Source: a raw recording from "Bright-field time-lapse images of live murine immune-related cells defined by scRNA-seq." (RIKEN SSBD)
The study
Single live mouse cells were filmed in bright field, then isolated by an automated cell picker and profiled by single-cell RNA sequencing, which gave each cell its type. One set covers three cell lines, the other primary peripheral blood mononuclear cells (CD4+ T, CD8+ T and B cells).

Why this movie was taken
It is one of many single-cell recordings in a collection linking label-free images to sequencing-defined types; it was not chosen for any event. It shows one primary CD8+ T cell; any other cell in view is of unknown type. No treatment, stimulus or control is recorded; medium, temperature and substrate are unknown. Nikon Ti2-E inverted microscope, 20x objective, one focal plane, greyscale transmitted light: brightness is optical contrast and depends on focus, not a reporter. 30 frames, 1 min apart, 0 to 29 min. The field is 32 x 32 µm, enlarged 4x (0.08 µm per pixel as shown; original 0.32 µm), with fixed contrast and no frames dropped or averaged. The crop appears re-centred on the cell in each frame (inferred), so travel cannot be read, and neighbours or debris may shift because the crop moves.

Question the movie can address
What do the cell's outline, size and internal texture look like over 29 min, and do they change?

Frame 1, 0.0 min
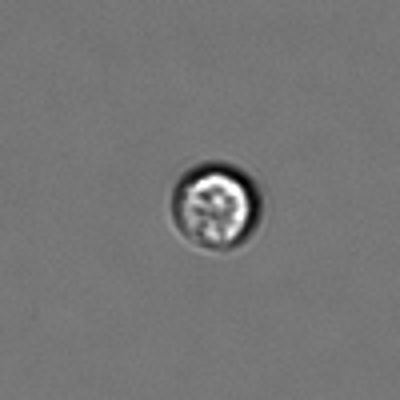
A CD8+ T cell from mouse blood, identified afterwards by its RNA, sits alone in the field. Such a cell is mostly nucleus: in resting lymphocytes generally, condensed chromatin fills most of the volume, and a thin shell of cytoplasm holds a few mitochondria, the centrosome and, in some cells, lytic granules. Beneath the membrane, an actomyosin cortex under tension, tied to the membrane by ERM proteins, keeps the cell round and its microvilli short. When chemokine, integrin ligand or antigen acts on a T cell, the cortex loosens on one side, actin pushes out a leading edge and a uropod forms behind, often within minutes. No stimulus is recorded here, so the movie asks whether the cell holds its shape or reorganises unprompted over half an hour.

At the start the cell is unpolarised. Its outline is smooth and almost circular, about 7 µm across, as expected for a small, probably unactivated lymphocyte, with no lamellipodium, uropod or blebs. The mottled interior probably combines clumped chromatin with overlying organelles, which bright field cannot separate. The cell's strong refraction and sharp, unbroken margin suggest an intact membrane, though one frame cannot prove viability. The uneven rim could reflect slight tilt or off-centre contents rather than polarity.

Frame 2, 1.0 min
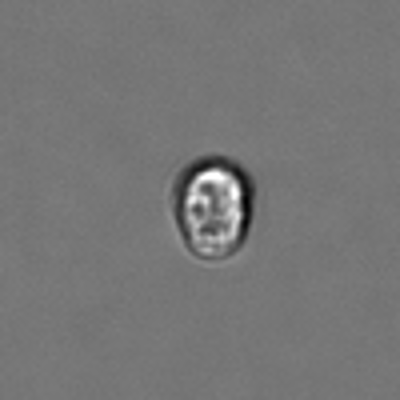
The T cell has broken its round symmetry within a minute, becoming an egg-shaped body about 8.5 µm long and 6.8 µm wide. Its projected area has grown by less than a tenth, so it has probably redistributed its contents rather than swelled. To hold an elongated shape against cortical tension, a lymphocyte needs uneven mechanics: typically, Rac- and Cdc42-driven actin assembly or a weaker cortex lets one region extend, while RhoA and myosin II squeeze the flanks. The slight shoulders at the broad end and the taper toward the other fit such a squeeze, but no distinct lamellipodium or uropod is visible.

The cell is also travelling. Against the fixed shading of the optics, it has moved about 9 µm with its narrow end ahead. That is a crawling speed for a T cell, but a loosely held cell carried by flow could move as fast.

The interior is rearranged too, so the nucleus and organelles have probably deformed or turned with the cell. A cell already elongated and first seen end-on could look similar after tipping over, so the initial roundness may not have meant it was unpolarised.

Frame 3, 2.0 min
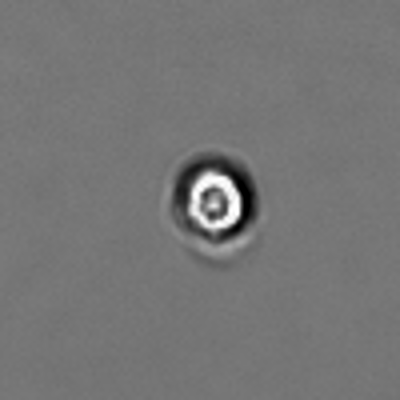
The T cell has pulled back from its egg shape, or tipped upright, within a minute: its dense body is now about 7 µm across and nearly round. Elongation therefore appeared in only one frame, and no stable polarity has been established. If the cell truly shortened, myosin II contraction along the cortex probably drew the cytoplasm and nucleus into a taller, more compact body. The interior's switch from mottling to concentric rings fits a taller cell or a shift in focus, so it is not evidence that chromatin or organelles rearranged.

The rounding is not symmetrical. The body comes to a small point on the side where the cell tapered before, and a faint crescent extends almost 2 µm beyond it. This could be a thin, actin-supported sheet of cytoplasm, too flat to refract strongly, or the narrow end tilted out of focus. The tipping explanation remains open, and neither front nor rear can be assigned.

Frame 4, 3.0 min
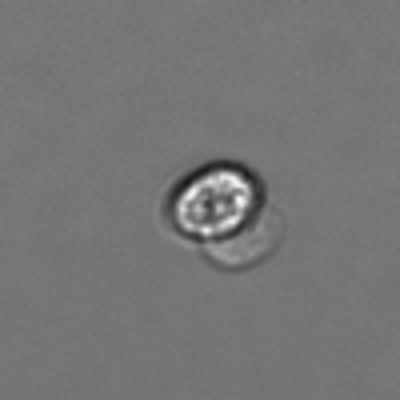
The T cell now carries a broad, pale lobe along one long flank, reaching nearly 3 µm beyond the dense body and bounded by its own thin, rounded margin. It occupies roughly the side of the earlier crescent, so that crescent was probably its edge, not a narrow cell end tilted out of focus. The lobe's weak refraction suggests thin or dilute cytoplasm, without nucleus or large organelles.

If it belongs to the cell, it could be a lamellipodium, spread by Rac- and Arp2/3-driven branched actin, or a bleb, inflated by myosin-generated pressure where membrane detaches from the cortex. The smooth arc favours a bleb, while the faint internal texture and breadth fit a sheet; one-minute sampling cannot separate them. An attached red-cell ghost or membrane remnant is also possible.

The dense body is again oval, about 8.5 by 6 µm, with mottling restored. Reversible tipping or deformation therefore still fits, and the lobe alone does not establish a migratory front.

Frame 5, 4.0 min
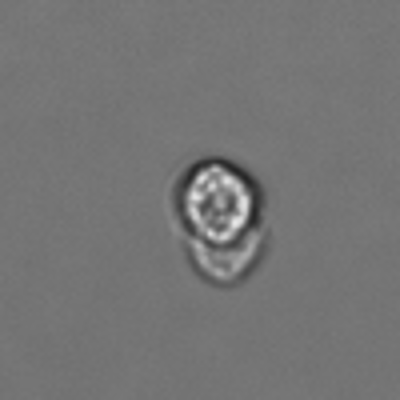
The T cell now has its dense, nucleus-containing body and pale lobe in line, giving it a polarised outline about 10 µm long. The lobe has narrowed from a wide arc along one flank to a blunt taper at one end, while still reaching about 3 µm beyond the body. Body and lobe have changed shape together, so they are probably mechanically coupled, which makes an attached red-cell ghost or remnant less likely. Tipping of a rigid cell alone would not readily explain the lobe's shift from flank to end.

The lobe's margins now refract more strongly, perhaps because cytoplasm has flowed in and thickened it, although a small focus change could add contrast. Its persistence and taper weaken the single-bleb reading, since blebs usually round up and retract quickly. An actin-supported protrusion with myosin II squeezing its base is now more plausible.

The lobe also lies on the leading side. The cell has travelled about 40 µm in 4 min and the lobe has gone with it, so it is not a stationary neighbour. A lamella ahead of the nucleus would fit, but the path is nearly straight, and round cells in sister recordings, including a B cell, drift the same way. Passive carriage therefore probably contributes, and a leading position alone does not prove crawling.

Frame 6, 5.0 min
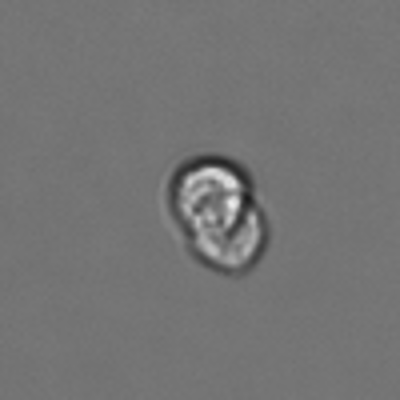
The T cell and its lobe now look more alike, and their outlines run together along one flank. At 4 min the dense body had a closed rim separating it from the lobe; on this flank the rim has opened and the bright interior tapers into the lobe. The lobe also refracts more strongly, within a thick, nearly continuous margin. Cytoplasm has probably flowed in and thickened it, although focus could exaggerate the contrast.

On the opposite flank, a sharp notch leads into an oblique dark cleft. This could be a fold or a local constriction where myosin II narrows the cortex; in crawling lymphocytes the nucleus can squeeze through such a waist behind a new protrusion. But the cleft also continues the line of the body's rim, as the edge of one rounded body lying over another would, so overlap at different heights is not excluded. Overall length has stayed near 10 µm. The lobe still leads as the cell travels at about 10 µm a minute, so body and lobe move as a unit.

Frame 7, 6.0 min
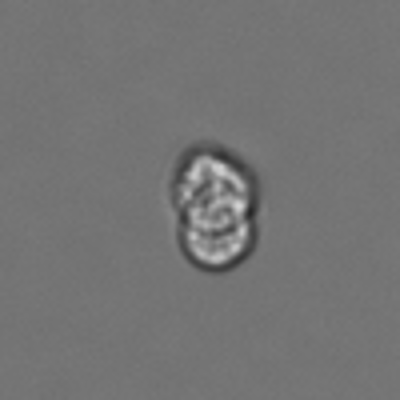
The T cell now has a waist on both flanks, where only one was notched before, giving it an hourglass outline. The waist is still about 6 µm wide against nearly 7 µm for the body, and overall length is 10-11 µm. The lobe has filled out into a smooth, strongly refracting dome on the leading side, while the trailing end has become angular with a softer rim. If this is one cell, cytoplasm has probably moved into the lobe as myosin II tightened a cortical band and squeezed the body. Dense texture has begun to shift forward, as it would if the nucleus were entering the constriction.

Inside, curved edges cross near the waist, and one dark arc runs between the notches as if continuing the body's outline through the lobe. A nucleus or fold could give such an edge, but so would two rounded bodies overlapping at different heights. Because the lobe is now nearly as wide as the body, a second cell or a remnant travelling with the first must be taken seriously, despite the single outline at the start. Nothing here establishes division: no chromosome separation or deepening furrow is resolved.

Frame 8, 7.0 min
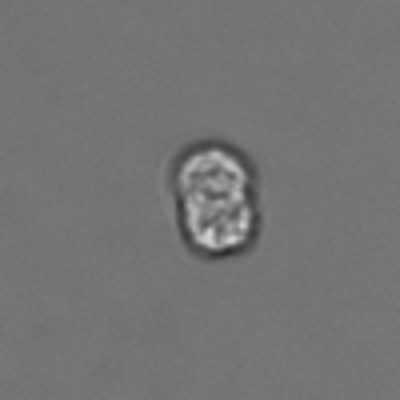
The T cell has relaxed most of its waist and shortened slightly, from about 10.6 to 9.8 µm, turning the hourglass into a blunt capsule. One flank is now almost straight, while the other keeps a shallow, stepped indentation. The cortical band that may have narrowed the waist has therefore loosened rather than tightened, which argues further against a division furrow.

The two ends have also exchanged character. The trailing end is now a smooth dome, and the leading end, formerly the lobe, is angular and filled with coarse mottling. If the cell kept its orientation, the nucleus or other dense contents may be passing through the waist into the lobe, as in crawling lymphocytes, leaving the emptied end to round up as a rear. The whole cell lurched about 14 µm forward in this minute, its largest step so far, and both ends advanced together.

A loosely held cell turning end over end as it is carried along, or two overlapping bodies of similar size coming level in focus, would give a similar picture. Leading and trailing ends can be named from the travel, but whether this is an active front cannot.

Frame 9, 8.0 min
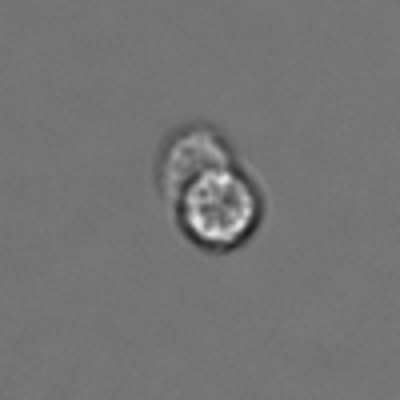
The T cell has sorted itself back into two unlike parts: a compact, nearly round body about 7 µm across and a pale lobe reaching 3-4 µm beyond it, set obliquely. The arrangement is now reversed with respect to travel: the dense body leads and the pale lobe trails. Dense contents, probably including the nucleus, have gathered at the leading end that was coarsely mottled a minute ago, while the smooth dome behind has lost most of its refraction. If the cell kept its orientation, this fits the nucleus having crossed the waist, with myosin II rounding the body and leaving thin cytoplasm behind. The lobe would then be a rear, although an end-over-end turn that carried it from front to back would look similar.

The body's almost closed rim crosses the lobe, and the body alone is about as wide as the whole cell at the start. A second cell or remnant at another height, slipping from ahead to behind as the pair moves, therefore remains a serious alternative. A very thin lobe would add little volume, so a single cell also remains possible.

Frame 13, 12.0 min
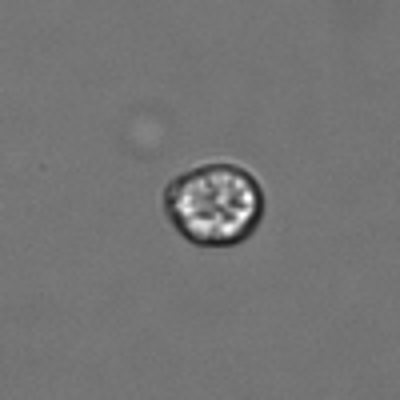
The T cell has lost its trailing lobe and is now a compact oval, about 8 by 7 µm, without a stable polarity. The lobe shrank to a crescent by 9 min and a faint rim by 10 min, returned as a very weak veil at 11 min, then disappeared. Withdrawal of a thin rear sheet, with its actin disassembling while myosin II tightened the cortex, would fit, but so would an object drifting out of focus. The cell has covered about 120 µm since the start, still nearly straight, so whatever formed the lobe travelled with it for about nine minutes.

The dense body deforms too. At 11 min it drew out a short point away from the veil, and by 12 min that point was gone while a small knob lay on nearly the opposite side. Probably the cortex weakens or pushes out locally and recovers, although rotation could carry one protrusion round.

A blurred, roughly 3 µm particle now lies on the trailing side. It was not on this patch of the dish when that came into view at 10 min, so it could be a shed remnant or drifting debris; no separation was seen.

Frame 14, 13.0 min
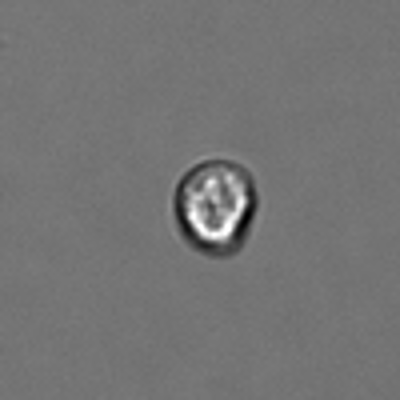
The T cell has either turned or reshaped through about a quarter-circle within a minute. It is still an oval of about 8 by 7 µm, but its long axis now lies nearly at right angles to before. The small knob that sat at one end is gone, and a pale, soft-edged cap about 1 µm deep now covers the end a quarter-turn away. With size, elongation and one distinct end all kept, the simplest explanation is a loosely held cell rolling in plane and carrying its knob round. Alternatively, the cortex could have pulled in the knob while actin or pressure pushed out fresh cytoplasm elsewhere, with myosin II drawing in the old ends.

The broad, smeared interior with its bright inner band probably reflects a focus or tilt change, so it does not show the nucleus reorganising. The blurred particle has left the view, so it was probably not firmly attached to the cell, though whether it was once the lobe stays open.

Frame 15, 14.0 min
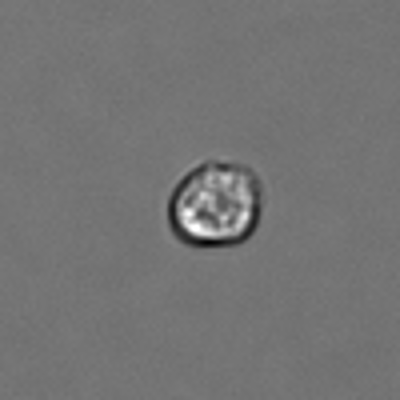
The T cell has drawn in or tipped away its pale cap, and its long axis has swung round by about 60°. It is no more compact for that: it still measures about 8 by 7 µm, with its projected area within a few per cent of before, which fits redistribution rather than shrinkage. An in-plane roll would keep the elongation, but it would not remove the cap, flatten one edge and raise a corner. So the cell must also have deformed or tilted out of plane. If it deformed, myosin II probably pulled the cap's cytoplasm back into the body and tightened the cortex there, leaving a flat, sharply refracting edge. The cell keeps travelling, though a little more slowly, at about 7-8 µm a minute.

One shoulder, roughly opposite the flattened edge, is angular with a weak margin, perhaps thin cytoplasm starting to extend or a tilted part of the cell. The straight edges suggest uneven cortical tension or a stiff nucleus pressing outward. The mottling has spread across the interior again, as it has after earlier blurred views, so it probably reflects focus or orientation rather than changing chromatin.

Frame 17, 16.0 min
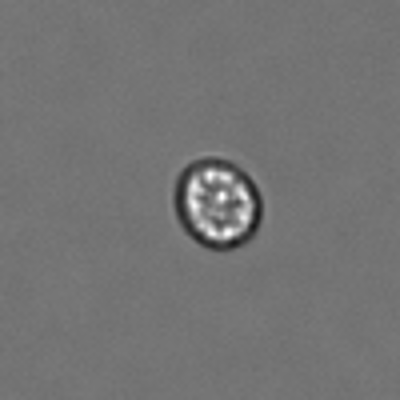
The T cell has smoothed out its angular shoulder and now has a simple, closed outline without a lobe, knob or waist. The shoulder's weak margin was not the start of a lasting protrusion, as I suggested at 14 min. By 15 min the cell was nearly round, about 7.2 µm across, and its formerly flat edge carried a shallow dent. A minute later the dent was gone and the cell was a smooth oval, roughly 7.8 by 6.7 µm, with little change in projected area. Actin support for the shoulder probably faded while myosin-generated cortical tension evened out the surface. The dent could have been a brief local contraction or a membrane fold.

The later oval could be mild deformation or an ovoid cell tipping, so it does not establish renewed polarity. The thicker, more even rim and ring of bright patches fit a taller cell or a focus shift; they do not show chromatin moving to the nuclear edge.

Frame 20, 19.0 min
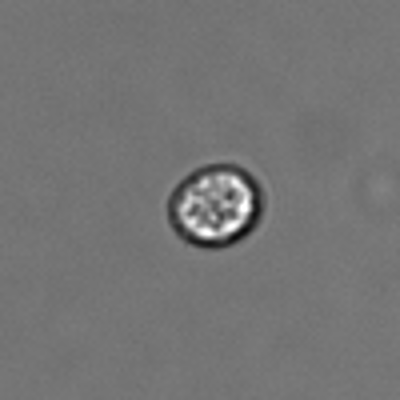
The T cell keeps reshaping on a small scale but builds no lasting front or rear. By 17 min the oval had sharpened into a lemon shape about 8.2 by 6.5 µm, with a weak margin at one tip. A minute later both points were gone, the long axis had swung by about 70°, and one flank carried a flat edge and a shallow dent. It is now a smoother oval again, about 7.9 by 6.7 µm, and its axis has swung a further 35° or so past that position, not back. Projected area has barely changed, so the cell shows no clear swelling or shrinkage.

The cell is still moving at about 7-9 µm a minute on much the same course, so a loosely held cell turning as it is carried along would explain some of the swinging axis. Turning alone would not erase points and make facets, so some deformation or out-of-plane tilt is needed. Probably local actin assembly and myosin II contraction rise and fade around the cortex, too briefly to become self-sustaining polarity. The brighter inner edge has stayed on roughly the same side while the axis turned, which weakens a simple in-plane roll, although oblique illumination could hold it there. The shifting mottling still does not establish nuclear change.

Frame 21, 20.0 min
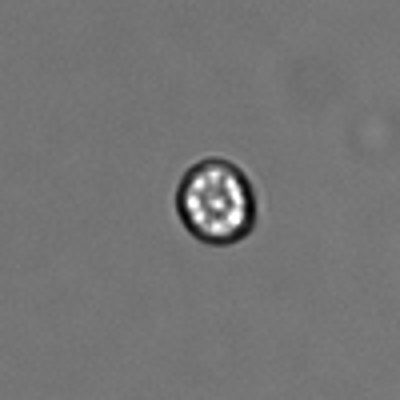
The T cell has drawn into a more compact, probably taller body, with its long axis lying nearly at right angles to its position a minute ago. It now measures about 7.2 by 6.3 µm, down from 7.9 by 6.7 µm, and its projected area is roughly 10-15% smaller. Water loss is an unlikely reason for a single small step. More likely, myosin II tension drew the flattened cell upward as weak actin support at its edges faded, or the ovoid cell tipped toward the optical axis. The darker, more even rim fits either, although a focus shift could narrow the apparent outline a little.

The cell has also slowed, covering about 4.5 µm in this minute after nearly 9 µm in the one before. It may be catching on the dish, or the drift that probably helped carry it may be weakening.

One flank remains flattened and ends in a blunt corner, so cortical tension or contact with the stiff nucleus is still uneven, but no protrusion grows there. The mottling has become a beaded ring around a bright centre, much as in the earlier compact view at 16 min. That recurrence points to lensing by a taller cell rather than newly arranged granules or chromatin.

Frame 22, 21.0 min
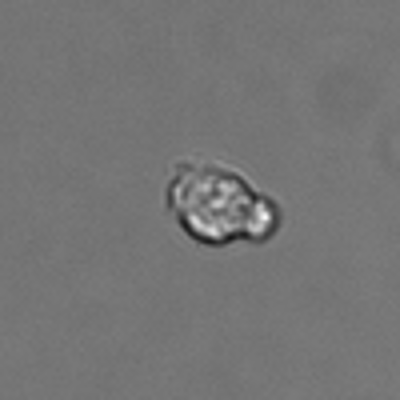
The T cell has abruptly broken its compact shape and, within a minute, become a two-ended body about 9.5 µm long. A rounded knob, roughly 3.5 µm across, joins the main body through a neck, while the opposite end has a thin, ragged margin with gaps and a second faint edge. It has also broken its course. Instead of continuing the way it was carried, it moved nearly 3 µm toward its ragged end, while the knob's tip stayed close to where that side of the cell had been.

Shape and movement now agree, so this looks like crawling. Actin assembly is probably spreading a thin, ruffled lamella at the leading end, while myosin II squeezes cytoplasm into a uropod-like knob that lags behind. In a sister recording of another CD8+ T cell, such a knob trails and the ragged end leads for many minutes. A pressure-driven bleb would give a similar knob, but would not by itself explain the reversal. The interior looks continuous through the neck, which favours a part of the cell over an attached particle.

Projected area has grown by perhaps 15%, and the rim and interior refract less strongly. Together these suggest that the cell has flattened, rather than swelled, although focus may contribute.

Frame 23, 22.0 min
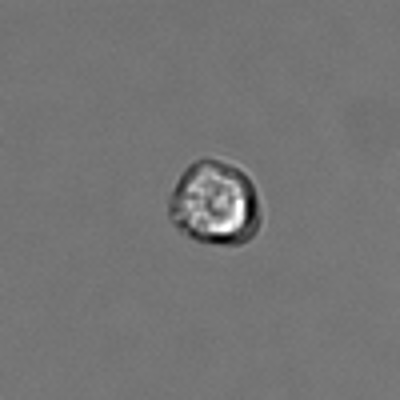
The T cell has completed a short crawling step and lost its two-ended form, gathering into a rounded, slightly angular body about 7.6 by 6.7 µm. Over the minute it moved a further 3.4 µm in the same general direction. Its ragged side gained 2-3 µm while the knobbed side caught up by about 4 µm, so the knob has been drawn in from behind rather than left. Only a faint crescent, less than 1 µm deep, remains outside the dark rim on about the same side. Myosin II contracting the rear is the likely cause, and projected area falls back by a little under a tenth as the cell gathers.

The knob was too brief to be the stable uropod of a migrating lymphocyte, and a bleb that retracted is still possible. But movement away from it over two minutes favours a short-lived rear. The crescent could be the knob's collapsed remains, or part of it tipped to another height. The margin on roughly the opposite side is still weak and notched, perhaps the remnant of the thin leading edge. The darker rim and brighter inner band suggest a taller cell, unless focus changed. The polarised shape has not persisted.

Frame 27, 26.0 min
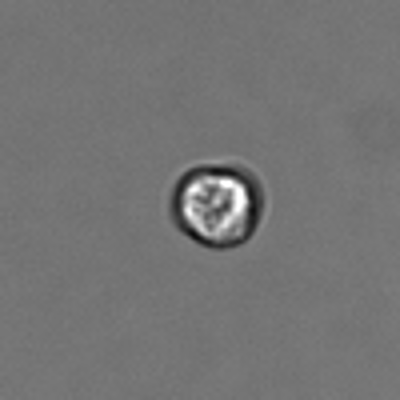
The T cell has stopped travelling but not stopped reshaping. From 22 to 26 min it stays within about 1 µm of one place, after the long run and the short crawl, so it is probably gripping the dish or has met no further drift. In place, it goes through another cycle of rounding, brief asymmetry and rounding. By 23 min it had absorbed the crescent and weak, notched margin, leaving a nearly round, evenly rimmed body about 7 µm across. It then became an oval with a pale, uneven edge at one end, and by 25 min a pear about 8.3 by 6.5 µm with a small tip. A minute later the tip was gone, and the cell is again compact, about 7.6 by 6.9 µm.

With the cell stationary, rolling along the dish cannot explain these changes, though tilting on the spot could contribute. Probably a patch of actin assembly or weakened cortex yields briefly before myosin II tension restores the rounded form. The new faint crescent lies roughly opposite the lost tip, so it is probably not that tip's collapsed remains. The bright inner arc, with a greyer corner outside it, could mark a nuclear edge or a fold. The continuous outline and repeated recovery argue against progressive blebbing or swelling.

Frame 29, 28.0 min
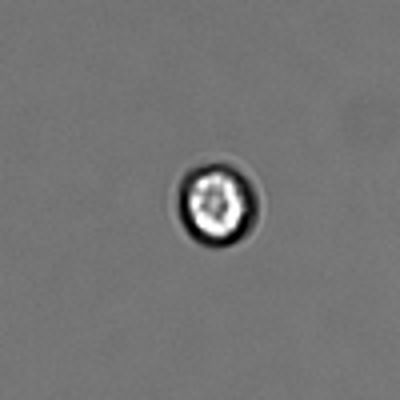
The T cell has drawn in its thin edges and become one of its most compact forms, an almost round oval about 6.9 by 6.3 µm with a closed outline. On the way, at 27 min, a faint veil less than 1 µm deep lay outside a weakened stretch of rim, roughly opposite the crescent seen at 26 min, and it was gone a minute later. A patch of cortex probably gave way, or a little actin pushed out a thin sheet, before myosin II tension pulled it back. A tilting cell could also bring a thin margin into and out of view.

Projected area is about 10% smaller, while the rim is darker and an even halo surrounds it. Together these fit a taller, more spherical cell better than water loss, though focus may add to the effect. The greyer corner inside the cell has gone, so it was probably a fold or tilt rather than a lasting nuclear edge. A similar compaction at 20 min lasted only one frame, so this one need not mean that the cortex has settled.

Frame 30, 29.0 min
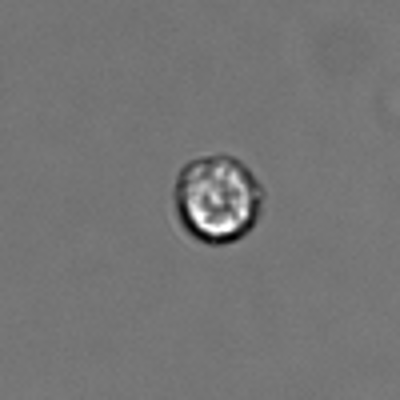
The T cell relaxes its compact shape within a minute, so the rounding at 28 min was again brief. It now measures about 7.3 by 6.9 µm, and its projected area is roughly 10% larger, reversing the earlier decrease. Lower cortical tension probably let it settle flatter, since the halo has faded and the rim has thinned around about half the outline, though tilt or focus could contribute. The mottling has returned with the flatter look and does not show chromatin changing.

The cell has also set off again, covering about 6 µm in its original direction after some six minutes in one place. It has probably lost its grip and been carried on. Human naive T cells on ICAM-1 likewise alternate between adherent and non-adherent states [PMC10562802], though adhesion is not visible here.

A nub well under 1 µm high sits on one flank, where the thin and thick stretches of rim meet. It could be a tiny bleb at a weak point in the cortex, a microvillus-like actin bump or a fold.

Over 29 min, the cell repeatedly deforms and returns to about 7 µm across, without lasting polarity, progressive swelling or division. Its resilience suggests a live, active cortex, but unrecorded conditions leave the trigger unknown.

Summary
A small CD8+ T cell keeps its shape through a balance. Myosin-driven cortical tension rounds it, while local actin assembly or a weakened cortex probably lets parts of it push out. Over 29 min, this cell repeatedly left the round form and came back, while travelling, stopping and setting off again. The optics' fixed shading lets the travel be read. For 20 min the cell ran almost straight for about 180 µm, at roughly 10 µm a minute and then 7-9. It began almost circular, about 7 µm across, and was an egg shape by 1 min. From 3 min a pale lobe stood out on the leading side. The pair reached 10-11 µm, shared a waist at 6 min and relaxed at 7 min. By 8 min the dense body led and a pale lobe trailed, fading to nothing by 12 min. The cell compacted and slowed at 20 min. From 20 to 22 min it moved about 6 µm on a new course, its ragged end leading and its knob lagging and then drawn in. It then stayed in place until 28 min, still reshaping, and moved on by 29 min. No lasting front, division or progressive swelling appeared. Tilt and focus probably contribute to some changes, and the lobe's identity is unproven.

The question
The movie answers this partly. The outline clearly changes: round at 0 min, lobed at 3-8 min (plain at 5 min), oval with a pale cap at 13 min, compact at 20 min, two-ended at 21 min and nearly round with a nub at 29 min. The dense body's size shows no net trend, starting and ending at 7-7.5 µm. Its projected area moves by roughly 10-15% between some frames, but one focal plane cannot give volume. The internal texture alternates between mottling (0, 29 min) and a beaded ring (20 min). Because the ring comes with compact views, lensing or focus could produce it, so chromatin or organelle rearrangement is not shown.

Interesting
First, at 20-22 min shape and movement agree: the ragged end advances about 3 µm while the knob lags, then the knob is pulled in. This is the best evidence for active crawling, with moderate confidence. The earlier straight run is less certain, because round cells in sister recordings drift the same way, so flow probably carried it. Fiducial beads on the dish and F-actin and myosin labels, filmed every few seconds, would separate crawling from drift.

Second, the pale lobe led at 3-6 min and trailed from 8 min, as dense texture shifted toward the leading end. The nucleus may have passed through a cortical constriction. My confidence is low, because crossing arcs at 6 min also fit two overlapping bodies travelling together, and an end-over-end turn would look similar. Live DNA and membrane dyes in three dimensions would decide.

Third, the cell compacted at 20 min, as it slowed, and at 28 min, just before it moved on. Brief rises in cortical tension may accompany gaining and losing grip. I am moderately sure of the outline change and the timing, but not of the cause. Two events are few, and volumetric imaging with adhesion contrast and a myosin reporter would test this.

